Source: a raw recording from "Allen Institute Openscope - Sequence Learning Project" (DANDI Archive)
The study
Head-fixed mice on a running wheel passively watch three 2 s natural movie clips (A, B, C) while two-photon microscopy images four visual cortical areas at two depths each. Random-order sessions come before and after training sessions, in which A-B-C is repeated for 50 min, then 20 min of random order follows. The authors ask whether neurons come to predict a learned sequence.

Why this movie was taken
It is one of many recordings in the collection, not chosen for its content. It covers repeats 301-311 of 500, 30 min into a training session; one earlier training session is on record. Awake female mouse 688426, 146 days old, Cux2-CreERT2;Camk2a-tTA;Ai93: GCaMP6f in upper-layer excitatory neurons brightens when a cell fires. Primary visual cortex (V1), 167 µm deep, single plane. Left: fluorescence. Right: same field as dF/F against each pixel's clip median, black 0% to white +55%; flickering speckle is noise. 142 frames, about 0.42 s apart (4 raw frames averaged), 0-59.32 s; 1.21 µm per pixel; motion-corrected and smoothed. B is on at 0 s; then C starts at 0.8 s, A at 2.8 s, B at 4.8 s, each repeating every 6 s. Mean running: 6-7 cm/s at 9-15 s, 11-15 cm/s from 54 s, otherwise 0.

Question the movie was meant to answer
Which cells change in brightness, when, and is there any relation to the clips, their order or running?

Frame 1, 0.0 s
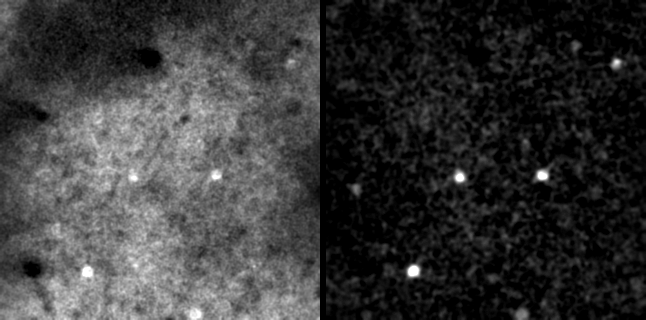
The tissue is upper layer 2/3 of V1, where excitatory pyramidal neurons combine visual input, relayed from the thalamus largely through layer 4, with local recurrent and top-down signals. Spikes open voltage-gated calcium channels, and GCaMP6f reports the calcium that enters, rising quickly but decaying over hundreds of milliseconds, so each bright soma reflects roughly the last second of firing. The diffuse glow is neuropil, the mesh of labelled dendrites and axons, and the unlabelled dark gaps are probably blood vessels.

The mouse has seen A-B-C for 30 minutes, so a cell locked to one clip could be driven by its images, by its place in the order, or by a learned prediction. A fixed order alone cannot separate these.

At this moment the mouse is still and clip B has been on for about 1.2 s. Firing is sparse, as is usual in layer 2/3: three well-separated somata exceed their medians strongly, a fourth at the upper right does so less, and a few others are faint. The soma at the field's lower edge, bright in raw fluorescence, is about a quarter above its median, so it too has probably fired, but modestly. Whether the active cells prefer B needs later repeats.

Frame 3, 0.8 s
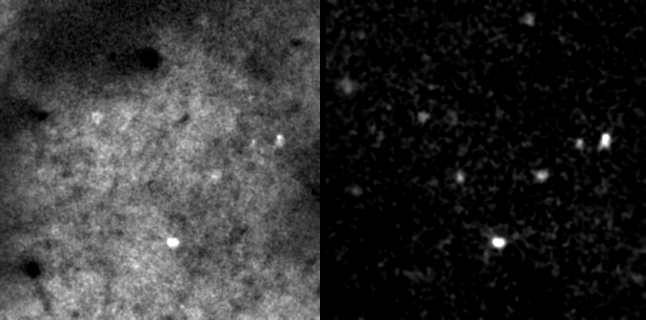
The active set turns over as B gives way to C: a few cells stop firing and others start, with the mouse still. The lower-left soma has lost most of its signal by 0.4 s, fast enough for GCaMP6f to be decaying after spiking stopped; the upper-right and lower-edge ones drop out. The two central somata stay bright until 0.4 s and then fade, so they probably fired later into B. In the same frame, 0.4 s before the switch, a soma beside the large dark vessel area and one near the centre are moderately active, so late B has its own small group.

By 0.8 s a soma below the central pair has risen from background to strong fluorescence within one frame, as has a structure to the right with a weaker neighbour. Such an abrupt rise suggests a spike burst. It falls at the switch to C, but each frame averages about 0.4 s, so C's onset, B's last images and anticipation all fit.

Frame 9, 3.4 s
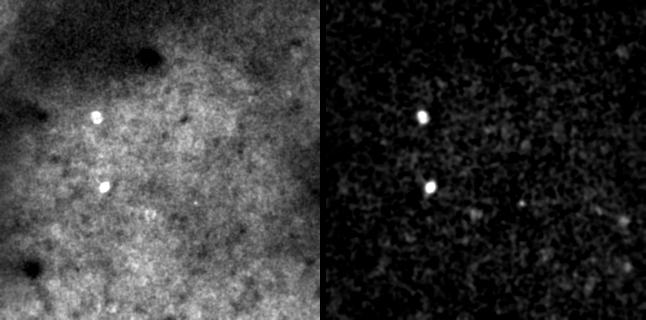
V1's small active group is replaced twice more, through C and into A, with the mouse still. The cells that fired around C's onset fade by 1.3 s as calcium is cleared, and by 1.7 s the plane is almost silent, so C's first second sustains little firing here. Late in C, a lower soma fires abruptly at 2.1 s and decays over two frames, while another above it brightens more gradually to 2.5 s.

Around the switch to A, two somata light up together at 2.9 s and are brighter at 3.4 s, which suggests continued spiking. The lower one lies about one cell width from the cell active at 2.5 s, so these are probably neighbours with different timing. The upper one first shows as a ring, as expected when GCaMP is excluded from the nucleus. It was also weakly active at 0.8 s, so it is probably not exclusive to A. Shared visual drive is likely, but one pass cannot separate it from prediction or chance.

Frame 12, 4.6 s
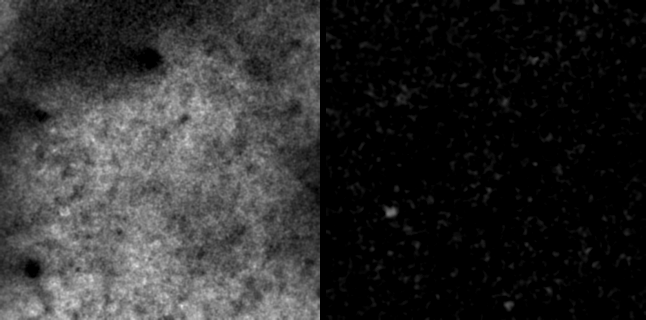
V1's response to clip A breaks up and fades over the clip's second half, while the mouse stays still. By 3.8 s the upper of the two strongly active somata has returned to near its median, while the lower one has dimmed but is still visible. Both have probably stopped firing strongly, with the lower cell stopping later or having more calcium to clear. A weaker group fires as they fade: two somata just beside the lower cell, a ring-shaped one nearby that was already faint at 3.4 s, and a pair far to the side. All are gone by 4.2 s, which fits a few spikes each.

One soma then fires alone at 4.2 s, and a different one about two or three cell widths away is weakly active at 4.6 s. The background also sinks about 2% below its median by then. Fine tissue structure stays as sharp as before, so falling neuropil activity or a change in blood absorption is likelier than focus drift. So no strong ramp precedes clip B here, just before the switch.

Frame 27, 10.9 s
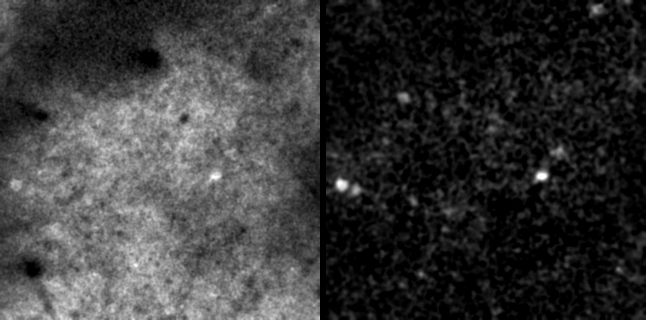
V1 now passes through a second cycle, and several cells return at the same point in the same clip. At 5.9 s, about 1.1 s into B, the lower-left and upper-right somata of 0 s fire strongly at the same places, the upper-right one starting a frame earlier; both are near their medians by 6.7 s. The soma beside the dark vessel area, active late in B at 0.4 s, then fires more strongly at 6.7 s, just before C. So B recruits three of the same cells at matching delays, which supports locking to its images or its place in the order. Another upper-right soma fires at 6.3 s without having done so in the first pass, so the group is not fixed.

C's middle is again nearly silent at 7.6-8.4 s. The ring-shaped soma from the first A onset returns at 9.3 s, more weakly, and a few other cells are moderately active at 9.7 s, so the response to A recurs with lower gain rather than vanishing.

By 10.9 s, as B starts, a central soma that was bright at 0 s and a close pair at the field's edge fire, and neuropil rises about 3%. The mouse is now running, which increases pyramidal visual responses in mouse V1 (PMC5030095), but late A or B's onset could contribute.

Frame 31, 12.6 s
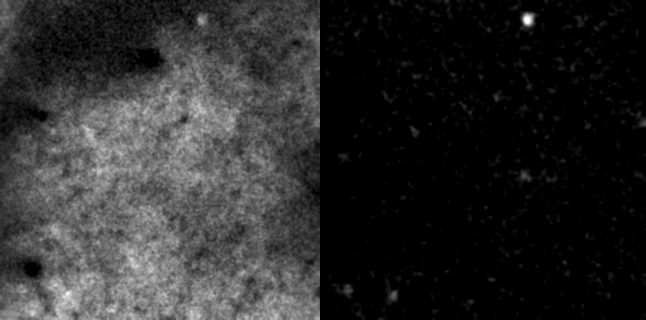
V1 moves through nearly all of clip B as brief, handed-off bursts. Running does not produce sustained broad firing: the central soma and the edge pair have largely returned to their medians by 11.4 s. By then a left-side soma and an upper-right one, both faint at 10.9 s, fire strongly. They too drop within about one frame, which fits short bursts.

At 11.8 s, 1.0 s into B, the lower-left soma of the first two passes fires again at the same spot, less strongly, together with another lower soma. Its upper-right partner stays silent. The lower-left cell has thus answered B at nearly the same delay three times running, so it looks locked to B with variable gain, while the pairing is looser.

By 12.2 s the plane is almost silent. At 12.6 s, just before C, the soma beside the dark vessel area fires abruptly, its third burst late in B. It could be driven by B's last images or anticipate C. The background sinks about 4% below its median although the mouse is still running. Tissue detail stays equally sharp, so reduced neuropil activity or more light absorption by blood is likelier than a focus shift.

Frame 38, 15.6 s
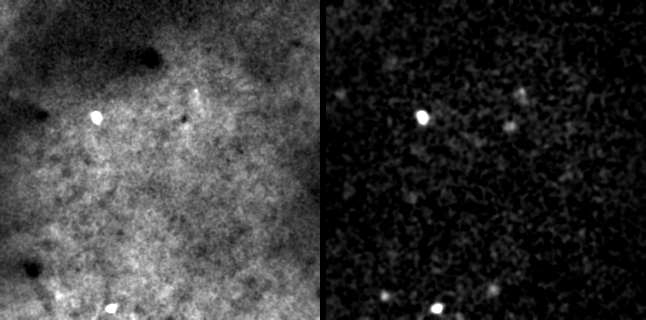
V1 fires through clip C more than in earlier passes, then recruits another group as A begins. The soma beside the vessel area is faint by 13.0 s, so its burst belongs to the end of B rather than to sustained C drive. At 13.5 s three separated lower somata fire about 0.7 s into C; one of them also fired in A at 3.8 s. The plane was nearly silent around this point in both previous passes, so that silence is not a fixed property of C. Running may have raised excitability, but trial-to-trial variability is enough to explain it.

By 14.3 s two of these have faded and the third is gone or nearly so, while the left-side soma active in B at 11.4 s fires again, now for several frames, which suggests repeated spiking and no strict clip preference. The weaker cell beside it is the one that brightened late in C at 2.5 s, a first repeat for late C.

Several weak cells appear just after A's onset. By 15.6 s, with the mouse stopped, the ring-shaped soma of the earlier A passes fires strongly again, with a lower-edge cell that was weakly active early in the previous A. This is the ring-shaped cell's third early-A response in three passes. Background recovered while the mouse was still running, so its earlier dip does not simply track running.

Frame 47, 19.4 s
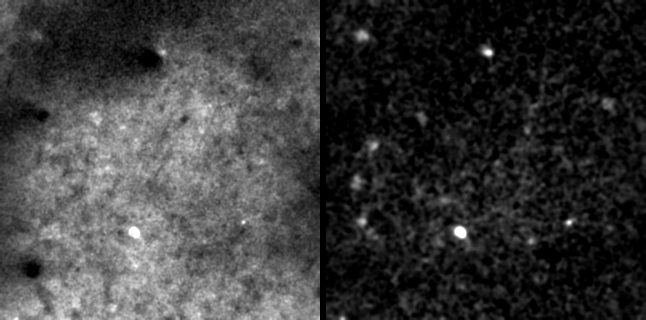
V1 falls nearly silent through most of clip B, then recruits a scattered group early in C, all with the mouse still. The two strong A cells collapse by 16.0 s, so their spiking was a brief burst; only the lower-edge one keeps a weak trace. At 16.4 s, late in A, an upper-right soma fires that also fired 1.7 s into the previous A, at 10.5 s, another hint of a cell tied to one moment of a clip. An upper-right soma active early in the previous B responds moderately 0.4 s into this one.

Nothing fires clearly at 17.7 or 18.1 s: the lower-left and upper-right B cells leave at most marginal traces, so this pass is a near failure for both. The soma beside the vessel area nevertheless fires again at 18.5 s, its fourth late-B response in four passes.

By 19.4 s, about 0.6 s into C, a lower soma is strongly active, with one on the rim of the large round vessel, a small structure to the right, perhaps a dendrite or cell edge, and weaker left-side cells. Neuropil also rises, about 5% above its median, consistent with broader input. Running is therefore not required for early-C firing. The ring-shaped A cell is faintly active too, so it is probably not exclusive to A.

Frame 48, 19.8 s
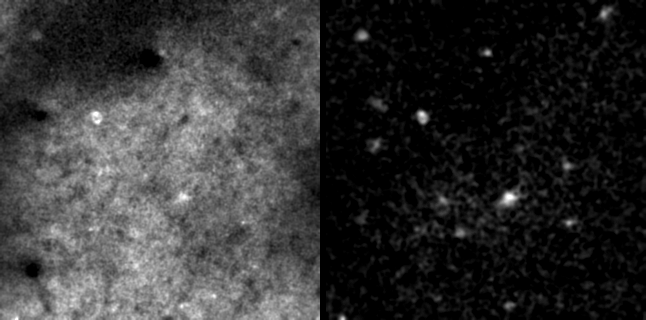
V1's early-C activity passes to different cells within one frame, about 1 s into the clip and with the mouse still. The strong lower soma loses more than half its signal, so its spiking was a brief burst and its calcium is clearing. The soma on the rim of the round vessel and the small structure to the right also dim. Meanwhile a central soma rises abruptly from background, and an upper-right one appears at the field's edge. The central soma is one of the three that fired 0.7-1.1 s into the previous C, so it may favour this part of C, at rest as well as during running.

The ring-shaped upper soma, faint at 19.4 s, now fires clearly. It is the cell that has answered early A, so its activity in C is more than a marginal trace, which weakens exclusive tuning to A. The upper-left soma stays moderately active, suggesting continued firing.

Neuropil falls back, so the broader input seen at 19.4 s was probably short-lived even as individual cells kept firing. C was nearly silent around this point in the first two passes, so the gain of these responses varies greatly from pass to pass.

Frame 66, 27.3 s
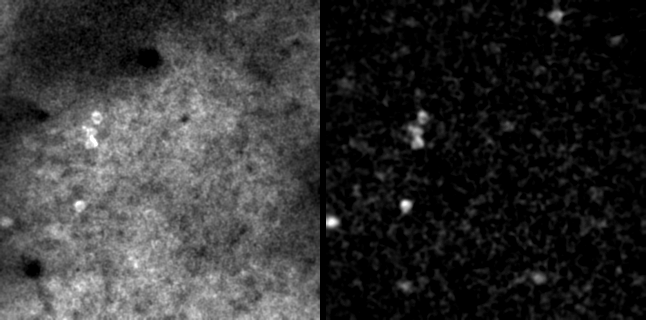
V1 keeps recruiting brief bursts as the clips pass, with the mouse still, and cells seen before return at their own moments. The soma on the round vessel's rim peaks at 20.2 s in C, and an upper-right one fires across the C-to-A switch, at 20.6-21.0 s. The ring-shaped soma again fires strongly early in A, at 21.0-21.9 s. As it fades, a soma nearer the centre fires about 1.1 s into A, with one at the lower edge.

B then brings its pair back: at 23.6 s the lower-left and upper-right somata of the first two passes fire together, within a larger scattered group. The ring-shaped cell joins this group and stays bright to 24.0 s, so it is clearly not exclusive to A. The late-B soma beside the vessel area misses this pass.

At C's onset, 24.8 s, the right-side structure that fired at 0.8 s fires again, with another cell near the edge. The central C soma returns weakly at 26.1 s, the late-C soma fires at 26.5 s, and the upper-right cell again bridges C into A. At 27.3 s the ring-shaped soma returns early in A beside two abutting somata. So each clip recruits a partly repeating sequence of cells, with gain and membership varying between passes.

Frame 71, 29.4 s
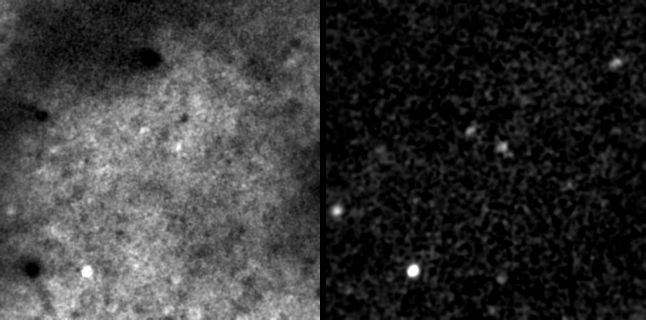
V1's early-A group gives way to a second one about 1 s into the clip, with the mouse still. The ring-shaped soma and its abutting neighbours drop out by 27.8 s, as four other somata fire. Three fade almost completely within a frame or so, but the one nearer the centre is still at its brightest at 28.2 s and decays to near its median by 29.0 s. That course suggests a longer or repeated burst followed by calcium clearance.

This central soma and the lower-edge one also fired about 1.1 s into the previous A, and the cell beside the small dark gap was moderately active 0.8-0.9 s into two earlier A passes. The lower-edge soma is not the one active at 15.6 s, which lies several cell widths away. So A drives an ordered sequence, with the ring-shaped cell early and these cells about 1 s in.

The plane is almost silent as B begins, so there is again no strong ramp before it. About 0.6 s into B, the lower-left B soma fires abruptly, with weaker upper-right, left-edge and central ones, and the background rises slightly. The upper-right soma is its usual partner, so the pair recurs, with variable timing and strength.

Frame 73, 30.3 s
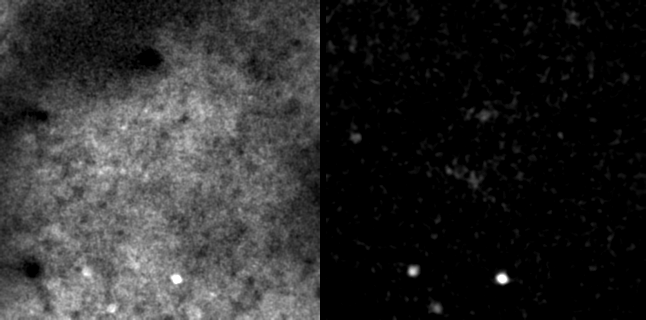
V1 sustains clip B's response for longer in this pass, then hands it to a second lower soma, with the mouse still. The lower-left B soma is still strong at 29.9 s, about 1.1 s into B, and only moderate by 30.3 s, so it probably kept spiking past its initial burst before its calcium began to clear. The upper-right soma is also active at 29.9 s, though weakly, then fades. The pair has again fired together near its usual delay, with the lower-left cell the stronger partner.

The second lower soma, barely visible at 29.4 s, fires abruptly by 29.9 s and remains strong at 30.3 s, suggesting later or repeated spiking. The left-edge cell has already gone, and the central one is no longer visible by 30.3 s.

By 30.3 s the background has swung from about 2% above its median to 3-4% below it across the plane. Fine tissue structure is unchanged, so this is not readily explained by focus. Falling neuropil activity is possible, and so is more light absorption by blood, since the drop is nearly uniform.

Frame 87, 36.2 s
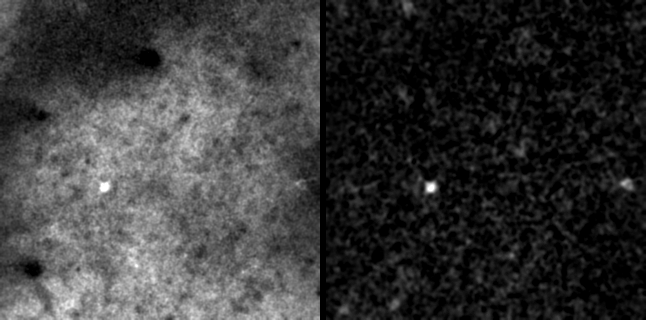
V1 goes quiet through most of clip C, then answers A and B with a few cells, with the mouse still. The second lower B soma is down to a weak trace by 31.1 s, and the late-B soma beside the vessel area is only weakly active at 30.7 s. No soma stands out from 31.1 to 32.4 s, so C passes nearly silent, unlike in the previous two cycles.

About 0.4 s into A, a lower-edge soma is moderately active, with a weaker left-side cell. It is the cell that fired in A at 15.6 s, and it was faint in B at 30.3 s, so it favours A without being exclusive. By 33.7 s the soma beside the small dark gap answers at its usual delay, near 0.9 s. The ring-shaped soma misses this pass, and by 34.1 s the plane is quiet.

In B, the upper-right soma of the pair fires moderately at 35.8 s, 1.0 s in, without its lower-left partner, so the two are not tightly coupled. At 36.2 s a left-centre soma fires strongly, with a weaker right-edge one. It is the lower of the two cells that opened the first A, so it can fire in either clip.

Background recovers early in A, dips by 34.1 s and recovers in B while tissue detail looks unchanged, so neuropil activity probably contributes.

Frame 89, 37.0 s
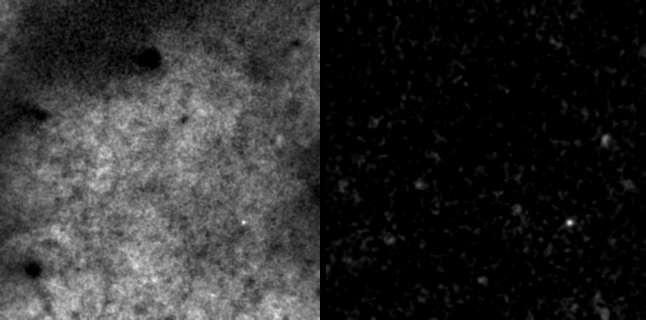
V1 lets its late-B firing die away and enters C with almost no active somata, with the mouse still. The left-centre soma drops from strong to near its median by 36.6 s, so its burst was brief and its calcium cleared quickly. The right-edge soma is weaker at 36.6 s and gone by 37.0 s.

At 36.6 s, 1.8 s into B, the soma beside the vessel area fires again, with a faint central cell. It has now been active at this moment in most B passes, so late B reliably recruits this one cell even though there is no population-wide ramp towards C. Both have dimmed by 37.0 s.

About 0.2 s into C, the only clear signal is much smaller than a soma, probably a dendrite or the edge of a cell lying mostly out of plane. It is the small structure seen early in C at 19.4 s, a tentative hint of early-C drive. The right-side structure that fired at the C onsets of 0.8 and 24.8 s lies elsewhere and is only marginally raised.

The background sinks across the plane while tissue detail stays sharp, which fits falling neuropil activity or a change in blood absorption better than a focus shift.

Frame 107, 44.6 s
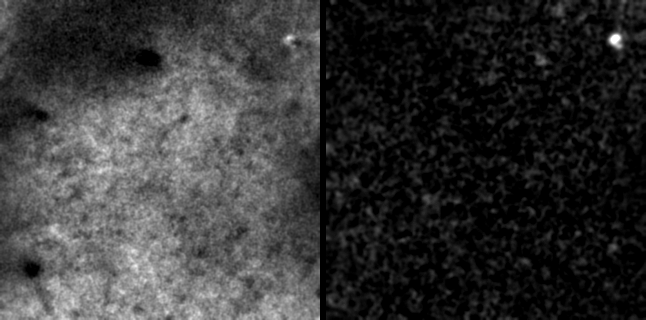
V1 runs through late C, A, B and the next C with few cells at a time, most of them cells already tied to those moments, and the mouse still. The late-C soma fires strongly about 1.5 s into C and is quiet by 39.5 s. In A, the ring-shaped soma fires moderately at 39.1 s and the cell beside the small dark gap at 39.5 s. At 40.0 s, 1.2 s in, the central soma and the lower-edge one fire strongly together, as they did in two earlier A passes. This early-to-late order of cells within A now recurs clearly. One left-side soma is raised from 39.5 s, peaks at the A-B switch and lingers into B, so it is not tied to one clip.

The lower-left B soma fires very strongly at 41.6-42.1 s without its upper-right partner, so the pair is not tightly coupled. The soma beside the vessel area follows at 42.5 s, late in B, and the right-side structure fires at C's onset at 42.9 s.

By 43.3 s the plane is nearly silent and background low, as around several B-to-C switches; neuropil decline is possible, but 19.4 s was an exception. Background recovers by 44.6 s, when the upper-right soma that twice bridged C into A fires strongly just before A. C's final images or anticipation could explain it.

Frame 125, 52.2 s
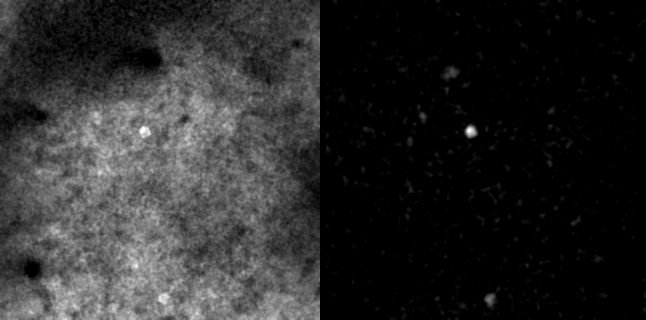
V1 now repeats cells around A and B at consistent delays, still with the mouse at rest. The upper-right soma bridges C into A at 45.0 s and again at 50.9 s, its fourth such pass; late C images, A's onset or anticipation fit. The ring-shaped soma fires very strongly from A's onset to about 0.6 s in, in both A passes (45.0-45.4 and 50.9-51.7 s), its usual timing. A lower-left soma fires with less fixed timing, 1.1 s into the first A but at the onset of the second, so it is less tightly locked.

The lower-edge cell of earlier passes fires about 1 s into both A passes, at 45.9 and 51.7 s. At 51.7-52.2 s the central soma fires beside it, as in three earlier A passes, then dominates as other cells fade.

B brings back its pair: the lower-left and upper-right somata fire together at 47.5 s, and the lower-left one stays strong at 48.0 s and moderate at 48.4 s. It is a neighbour of the strong lower-left A cell, not the same one. The right-side structure then fires at C's onset at 48.8 s, the central C soma at 50.1 s and the late-C soma weakly at 50.5 s.

The background sinks about 4% by 52.2 s with tissue detail unchanged, so neuropil or blood absorption is likelier than focus.

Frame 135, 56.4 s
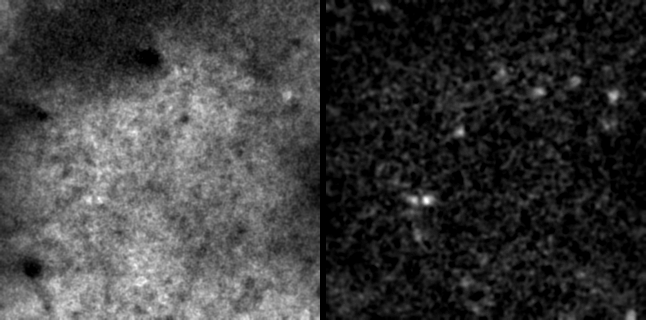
V1 now shows that one cell can fire strongly in two different clips, then broadens its activity well after running begins. The central A soma is gone by 53.0 s, 0.2 s into B, when a left-centre soma fires very strongly with another at the right edge. The left-centre cell has mostly dimmed by 53.4 s and is at its median by 54.3 s, then fires again at the same spot 0.7 s into C, so it is not specific to B or C. The lower-left and upper-right B pair misses this pass entirely. Later in B, the second lower soma of 29.9 s fires at 54.3 s, and the soma beside the vessel area fires strongly at 54.7 s, at its usual late-B moment.

Fast running starts near 54 s, yet only scattered weak signals remain at 55.1 s and one cell dominates at 55.5 s. Two upper-right somata fire at 56.0 s. By 56.4 s, just before A, a close pair of neighbours and several scattered upper somata are moderately active, and neuropil rises about 4%. One of the pair is the late-C soma, at its usual delay. Arousal with locomotion may be adding drive, but late-C input, anticipation of A or running-related brain movement could contribute.

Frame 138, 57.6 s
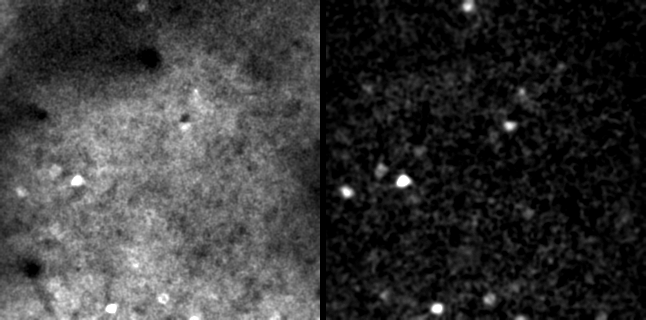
V1 carries the group active before A into a relay among neighbouring cells, then recruits a larger set, while the mouse runs fast. Of the close pair seen at 56.4 s, the late-C soma fades by A's onset at 56.8 s, as it usually does, while the other fires very strongly. By 57.2 s that cell is dimming and a third neighbour has fired, reaching its peak at 57.6 s. Staggered bursts in nearby cells could reflect different image preferences or local excitation; one pass cannot tell.

Two cells on opposite sides of a small dark gap, probably a vessel, fire at 57.2 and 57.6 s. The second is the A cell seen there at 39.5 s, again about 0.8 s into A. By 57.6 s left-side and lower-edge somata also fire strongly. The lower-edge cell is the one that fired early in A at 15.6 s, which fits A-related drive. The ring-shaped A cell does not join.

Neuropil stays about 3-5% above its median from 56.4 to 57.6 s while running continues, so locomotion or the broad early-A firing may be supporting it. Strong early-A firing also occurred at rest, so running is not required.

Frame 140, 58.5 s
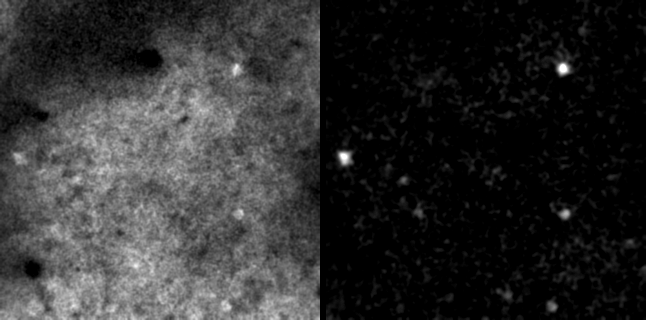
V1 breaks up its large early-A group and hands over to a smaller, widely spaced set late in A, while the mouse keeps running fast. The lower-edge, left-edge and dark-gap somata have largely faded by 58.1 s, which suggests brief bursts. The third neighbour of the left-side trio is still bright then and only a trace at 58.5 s, so it probably spiked longer or had more calcium to clear. The second lower-edge soma, several cell widths from the first, is brightest at 58.1 s, about 1.3 s into A. It is the cell that fired about 1 s into earlier A passes, so it keeps nearly the same delay while the mouse runs.

By 58.5 s, about 0.3 s before B, an upper-right soma and a different left-edge one fire strongly. The upper-right one also fired 1.7 s into A at 10.5 and 16.4 s, so A's final images are a good candidate for its drive, although anticipation of B is not excluded. A ring-shaped right-side soma, also active late in A at 16.4 s, stays moderately active across both frames. There is no population-wide ramp.

The background sinks to about 1% below its median despite continued running, so locomotion is not sustaining a broad rise.

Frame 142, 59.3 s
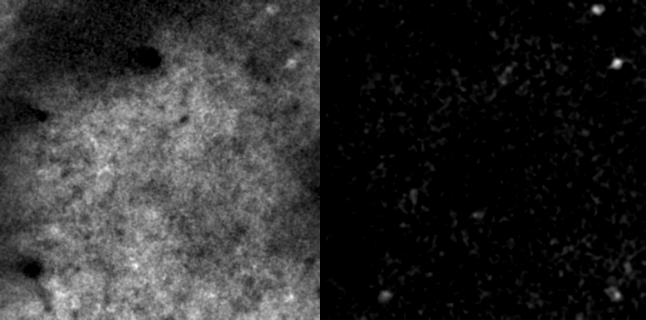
V1 drops its late-A cells as clip B begins, then recruits another sparse set, while the mouse still runs fast. The strong upper-right and left-edge somata fall to faint traces by 58.9 s, 0.1 s into B, so their spiking was a brief burst that B's onset did not sustain. The right-side ring-shaped soma also fades. The plane is nearly silent in that frame, so fast running alone does not keep these cells firing.

By 59.3 s, 0.5 s into B, two somata near the upper-right corner fire clearly, with weaker lower-left and lower-right ones. One is the upper-right member of the B pair; the other was active early in B at 11.4 and 17.2 s. The lower-left cell is not the other member of the pair, which usually peaks later in B and may simply not have fired yet.

Across this minute, a set of cells fires at its own moment in A, B or C in about half or more of the passes, while others fire irregularly or in several clips. Whether each responds, and how strongly, varies. Running has no consistent effect, and a fixed order cannot separate image drive from learned prediction.

